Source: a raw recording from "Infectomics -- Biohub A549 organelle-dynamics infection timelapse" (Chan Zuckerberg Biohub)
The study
Live A549 human lung adenocarcinoma cells carrying fluorescent reporters are imaged over time on Mantis, a correlative label-free and light-sheet microscope. With this marker the archive holds 45 dengue fields (MOI 5, five wells) and 9 uninfected control fields (one well). Fields of one well can overlap, so they are not independent replicates.

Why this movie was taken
It is one dengue field of this collection on organelle dynamics during infection, not chosen for what it shows; it may be uneventful. Left: fluorescence, green = SEC61B (endoplasmic reticulum), magenta = pAL40 (viral infection reporter). From general knowledge, not the record, flavivirus sensors of this kind are anchored in the ER and move into the nucleus once the viral protease cuts them. Right: label-free phase of the same field, one plane. 67 frames, 30 min apart, 3 to 36 h after infection (taking the archive's 'hours post perturbation' as the first frame); 0.227 µm per pixel. Fluorescence is a projection that may not span the cells' whole depth, at gamma 0.7 and fixed contrast; the brightest parts can saturate. Bleaching, drift and focus are uncorrected.

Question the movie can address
Do reporter distribution, ER signal and cell shape change over the recording, and if so when and in which cells?

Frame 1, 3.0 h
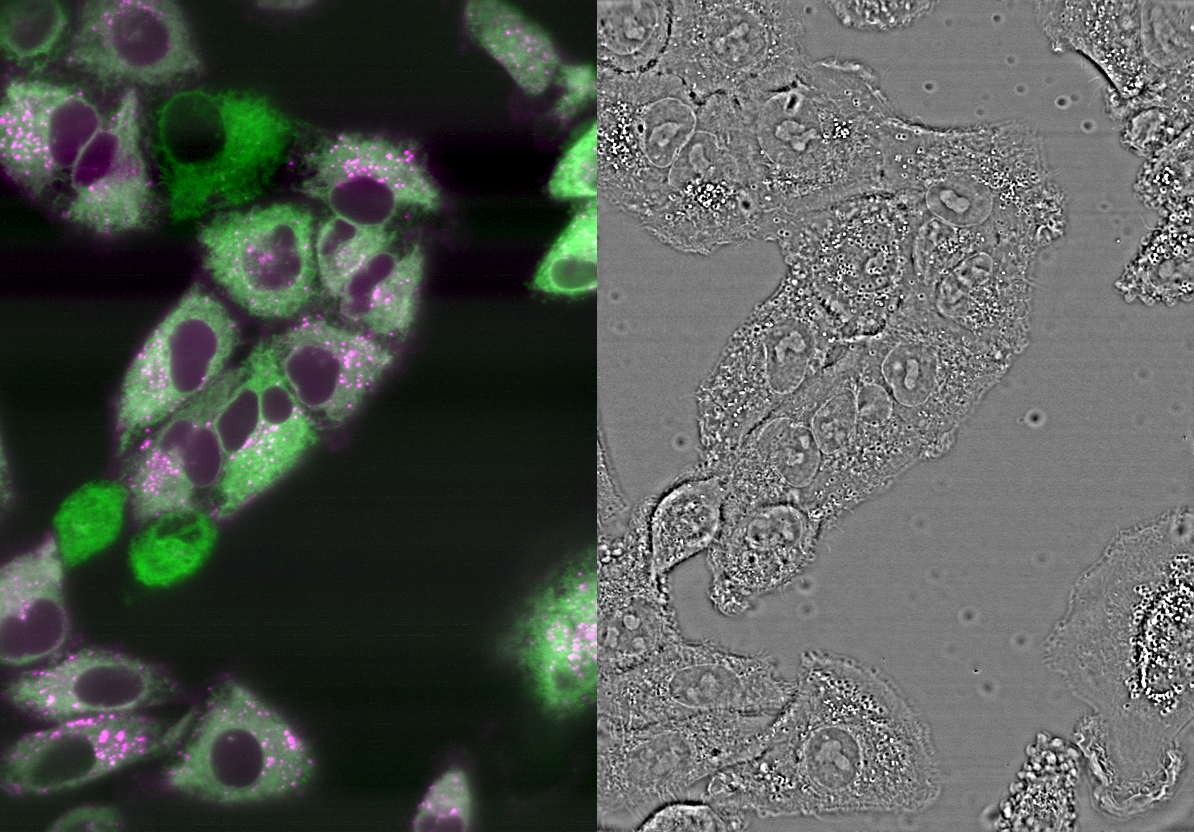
These are A549 lung epithelial cells, and the system under test is their endoplasmic reticulum, the membrane on which dengue virus translates its polyprotein and builds its replication compartments. SEC61B, a subunit of the translocon that threads new proteins into the ER, marks that membrane. pAL40 is thought to be tethered to it until the viral NS2B-NS3 protease cuts it free to enter the nucleus, so nuclear gain would report viral protein production inside a given cell.

At 3 h the cells look intact and show no clear sign of protease activity. SEC61B outlines smooth nuclear envelopes and a reticulum reaching the cell margins, while pAL40 overlaps that reticulum and leaves the nuclei dark by comparison; their faint signal may be out-of-focus light or a little free reporter. This fits other work, where dengue entry and first translation take hours. pAL40 also collects in puncta, often beside the nucleus, probably lysosomes or reporter aggregates rather than viral structures this early.

Expression is uneven: a large SEC61B-rich cell at the top of the central island and two compact ones at its lower end carry little visible pAL40, so infection there could go unreported. Phase shows prominent nucleoli, granular cytoplasm and thin spread margins, with a few rounder cells already present.

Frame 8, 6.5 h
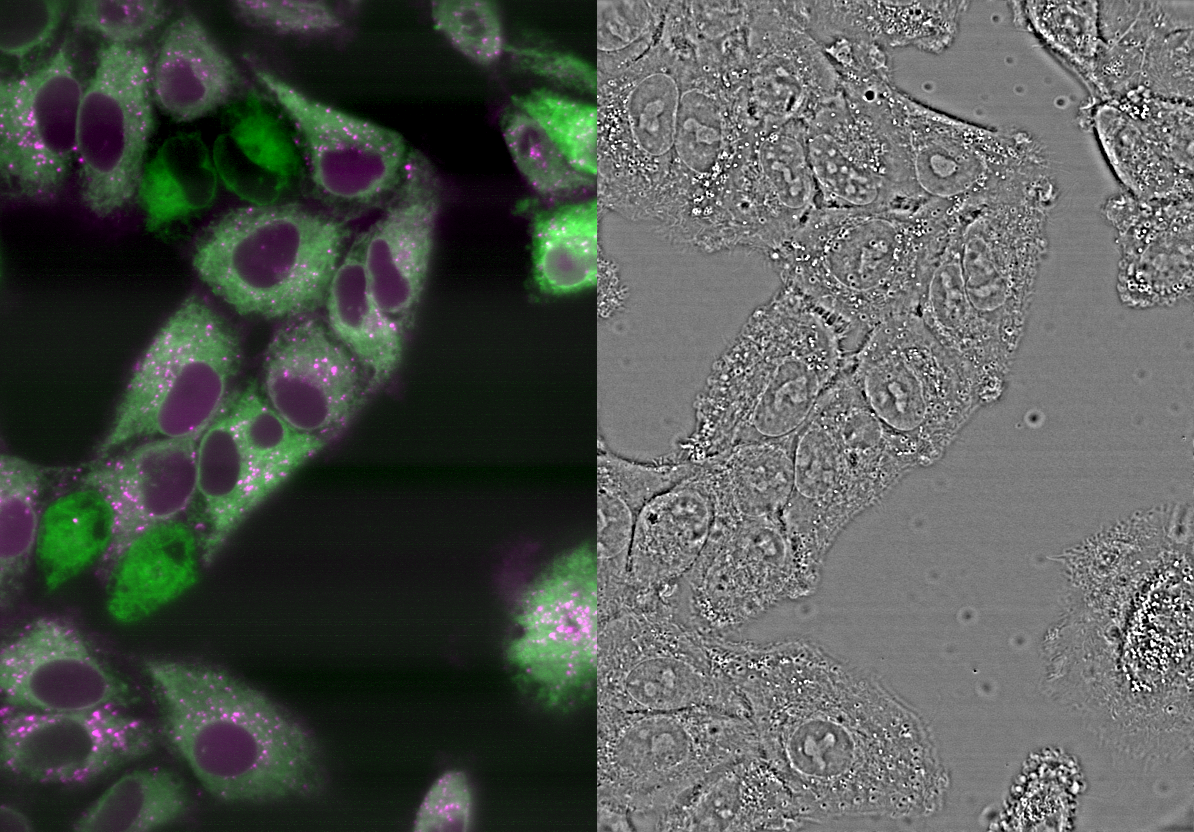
The cells are still cycling this early after virus addition. The SEC61B-rich cell at the top of the island divides: its ER draws into a compact ring around a SEC61B-poor centre at 5.5 h, probably the spindle and chromosome zone. By 6.0 h two daughters with SEC61B-lined nuclei are present, and by 6.5 h they are spreading. The ER was thus partitioned and the nuclear envelopes rebuilt within about an hour. An elongated cell near the upper right edge probably divides too, rounding at 5.5 h before two cells appear.

The two compact cells at the island's lower end flatten and join it, so their earlier shape was not cell death; they may be recent sisters.

pAL40 stays reticular and punctate, but cleavage may be starting in single cells. The broad spread cell below the island gains about 80% in nuclear pAL40 between 3 and 6.5 h while its cytoplasmic reporter falls. SEC61B over that nucleus stays level, so out-of-focus ER light is a poor explanation, and the elongated cell on the island's left flank barely changes, so the gain is not field-wide. A little free reporter is still possible. SEC61B shows no clear ER remodelling outside the dividing cells.

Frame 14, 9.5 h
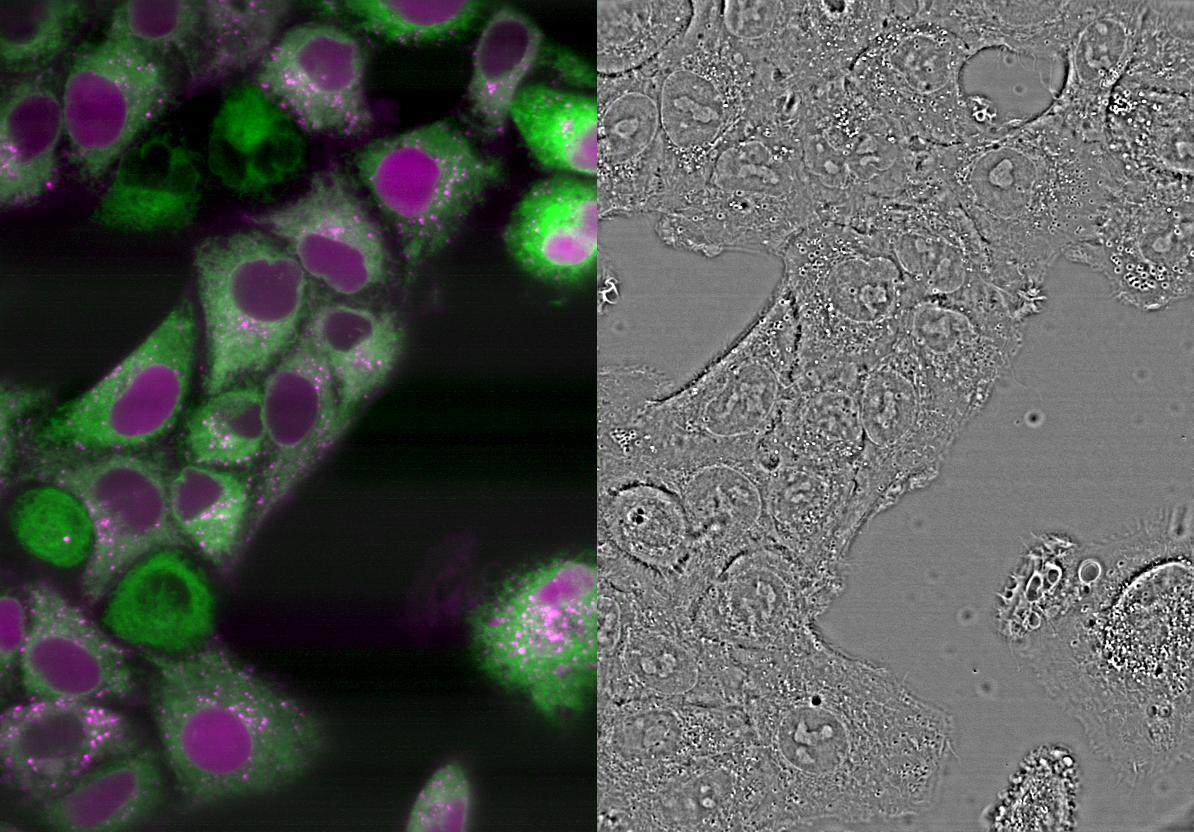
Dengue protease activity is now probably detectable, in some cells before others. In the cell at the island's upper right, nuclear pAL40 climbs steeply from about 7.5 h and has roughly tripled by 9.5 h. The broad cell below, which began rising earlier, keeps climbing and nearly doubles between 7 and 9.5 h. The elongated cell on the island's left flank gains less in its nucleus, but its cytoplasmic reporter falls by more than half, leaving SEC61B alone there, as expected if reporter is cut from the ER and imported. In other work with a similar ER-anchored reporter, dengue-driven nuclear entry also began near 8 h and mock-infected cells showed none [PMC9640912]. Uninfected fields of this experiment keep nuclei at about half the cytoplasmic level at this time. Central neighbours stay much dimmer, which probably reflects differing entry or translation times.

None of these three divides, so nuclear envelope breakdown does not explain the gain. Their SEC61B reticulum and shape show no gross disruption, so the reporter shift precedes visible damage.

Division continues: a lower-island cell with one large and one small nucleus rounds at 7.5 h, becomes two by 8.0 h, and its daughters respread with dim nuclei. The SEC61B-rich daughters have lobed nuclear outlines, possibly from imperfect chromosome segregation.

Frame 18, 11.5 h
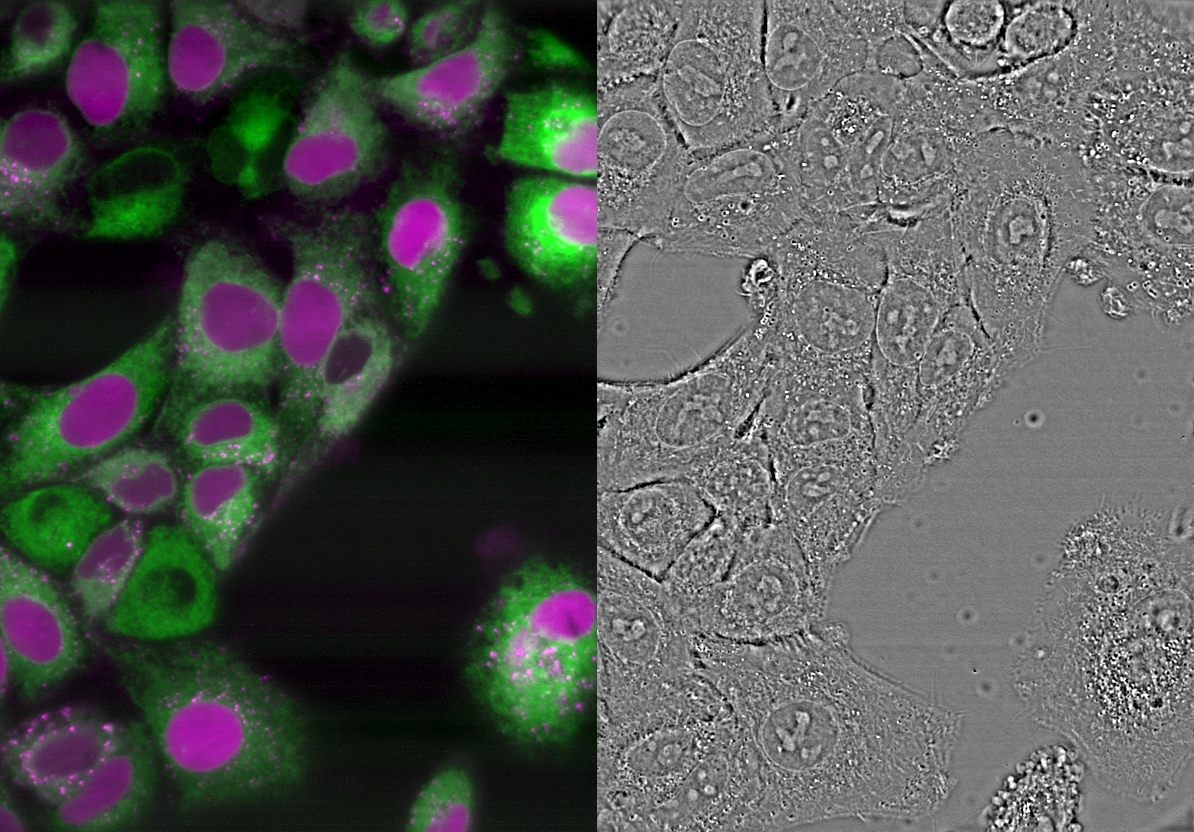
Protease activity is probably spreading to more of the island, with cells crossing the threshold at different times. The elongated central cell brightens its nucleus steadily from 10 h and is strong by 11.5 h. The upper-island cell with the indented nucleus, several upper-left cells and the small lower-island daughters also gain nuclear pAL40. The small-nucleus cell on the island's right edge keeps a dark nucleus despite ample cytoplasmic reporter, a useful control against a field-wide drift; it may be uninfected or simply later.

The early responder at the island's upper right draws in its spread margins and elongates while its nucleus shrinks in outline. That compaction could concentrate the reporter, so its latest brightening need not all be new cleavage. Migration or early stress could explain the shape change.

Mitosis continues: a lower-island cell rounds at 10.5 h with pAL40 dispersed through it, splits by 11.0 h, and its respreading daughters have reporter in their nuclei by 11.5 h. A cell at the top edge rounds and probably divides too. SEC61B shows no consistent ER collapse.

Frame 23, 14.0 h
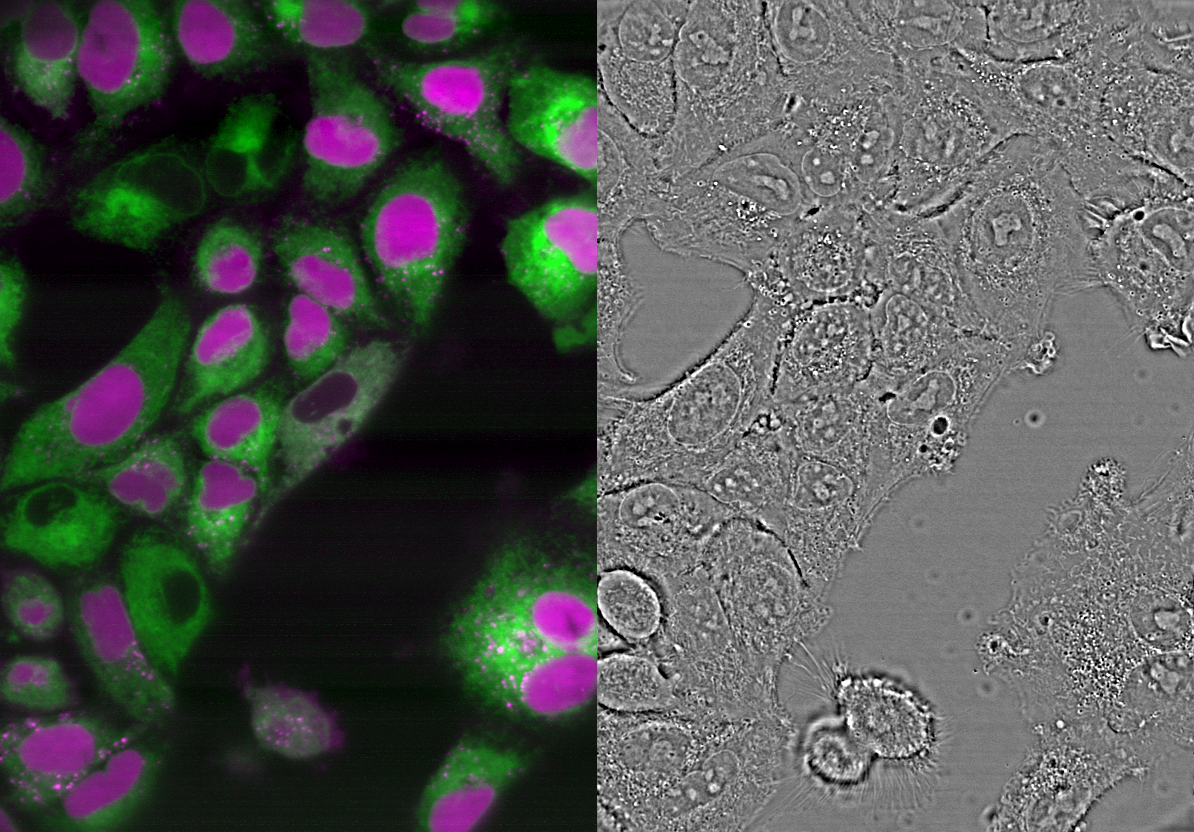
Protease-positive cells are still entering and completing mitosis, so infection at this stage has not stopped division. The elongated central cell rounds by 13.0 h and is two cells by 13.5 h; its large left neighbour rounds at 13.5 h and has divided by 14.0 h. In both, pAL40 leaves the nucleus for the whole cell and is back in the daughter nuclei within about 30 min to 1 h, as expected if cut, soluble reporter disperses when the envelope breaks down and is re-imported. A left-edge cell probably divides the same way.

The broad cell below suddenly loses its nuclear pAL40 to the cytoplasm at 13.5 h while still flat, then contracts into a lobed, rough body on retraction fibres. This may be mitotic entry or death; its later fate should decide.

The early responder's nucleus re-expands and stays bright, so compaction does not account for its signal. The right-edge cell keeps a dark nucleus but spreads and gains a vacuole-like gap, so reporter cleavage is still not universal.

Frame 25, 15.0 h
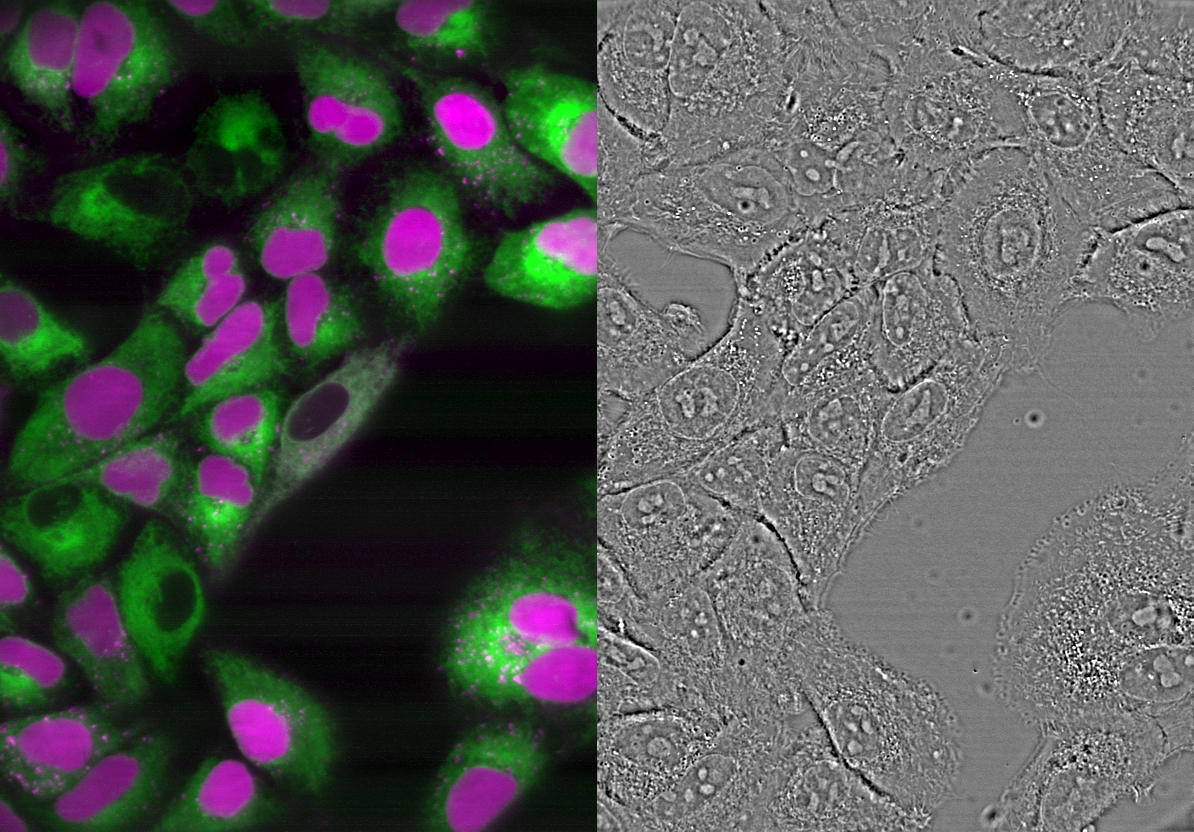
The broad cell below the island was dividing, not dying. Its lobed body at 14.0 h resolves by 14.5 h into two cells with bright nuclear pAL40, and by 15.0 h both have flattened. The earlier sudden loss of nuclear reporter was therefore envelope breakdown, with re-import once the envelopes re-formed. The small round pair at the left edge likewise spreads with reporter-filled nuclei. Protease-positive cells can thus still finish cytokinesis and re-adhere within about an hour.

Several nuclei change shape after division. The central daughters grow elongated or two-lobed nuclei, and the upper-island cell's indented nucleus becomes clearly bilobed without dividing in this interval. Squeezing by neighbours and the cytoskeleton or uneven envelope reassembly could explain this; infection is not required.

The right-edge cell keeps a dark nucleus, and its vacuole-like gap shrinks and disappears by 15.0 h, so that was transient rather than progressive damage. SEC61B remains reticular in most cells, with no shared collapse.

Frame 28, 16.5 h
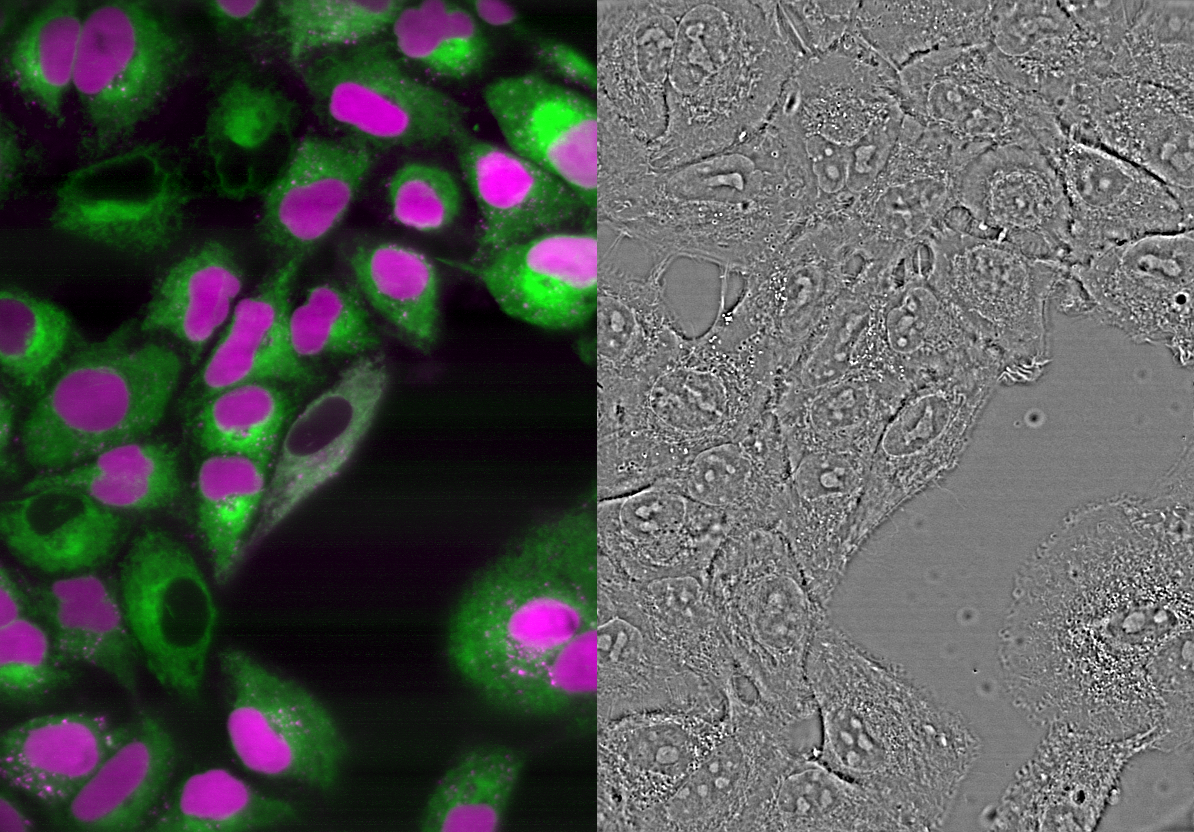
The ER reporter is partitioned through another protease-positive mitosis. The broad cell at the island's upper right, probably the early responder, develops an indented nucleus at 15.5 h and has rounded on retraction fibres by 16.0 h. Its pAL40 now fills the cell out to the cortex, while SEC61B membrane is drawn into curved sheets around a central SEC61B-poor zone, probably spindle and chromosomes. By 16.5 h two daughters carry nuclear pAL40, one already flattening. Hours of strong reporter cleavage therefore did not prevent ER partitioning or nuclear reassembly here.

Nuclear lobing also proves reversible: the upper-island cell's bilobed nucleus merges into a smooth elongated one, and one central daughter's does much the same. This favours mechanical deformation or delayed envelope smoothing over nuclear fragmentation.

The right-edge cell still keeps a dark nucleus. A round, reporter-free vacuole appears in its cytoplasm at 15.5 h and is gone by 16.0 h, perhaps a large endocytic vesicle. SEC61B shows no shared collapse.

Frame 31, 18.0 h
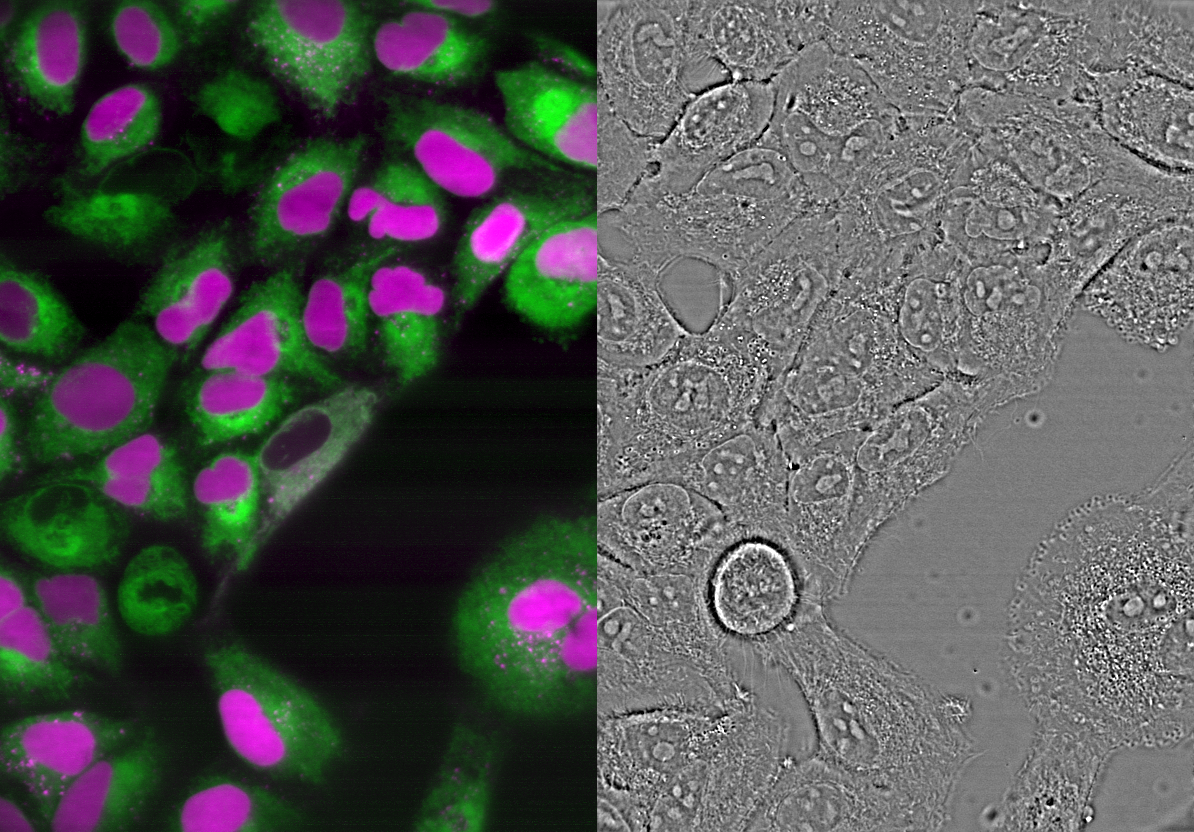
Mitosis continues in both protease-positive and reporter-poor cells. In the upper-left pair, the larger cell releases its nuclear pAL40 into the cytoplasm at 17.0 h, contracts into a rough two-lobed body by 17.5 h, and is two cells with reporter-filled nuclei by 18.0 h. Envelope breakdown, division and re-import thus fit within about 1.5 h. The lower-island cell with abundant SEC61B but little pAL40 rounds by 18.0 h, its ER excluded from an irregular central zone, probably chromosomes and spindle. Its infection status cannot be read.

The two new daughters at the island's upper right re-form misshapen nuclei. One has a side lobe by 17.0 h, joined only narrowly by 18.0 h; its sister's nucleus is scalloped by then. The lobes retain reporter, so import is working and no gross leakage is seen. In both, SEC61B-rich cytoplasm sits against the indented side, so cytoskeletal forces may contribute, but mis-segregated chromosomes or infection remain possible.

The right-edge cell still keeps pAL40 out of its nucleus, and SEC61B shows no shared collapse.

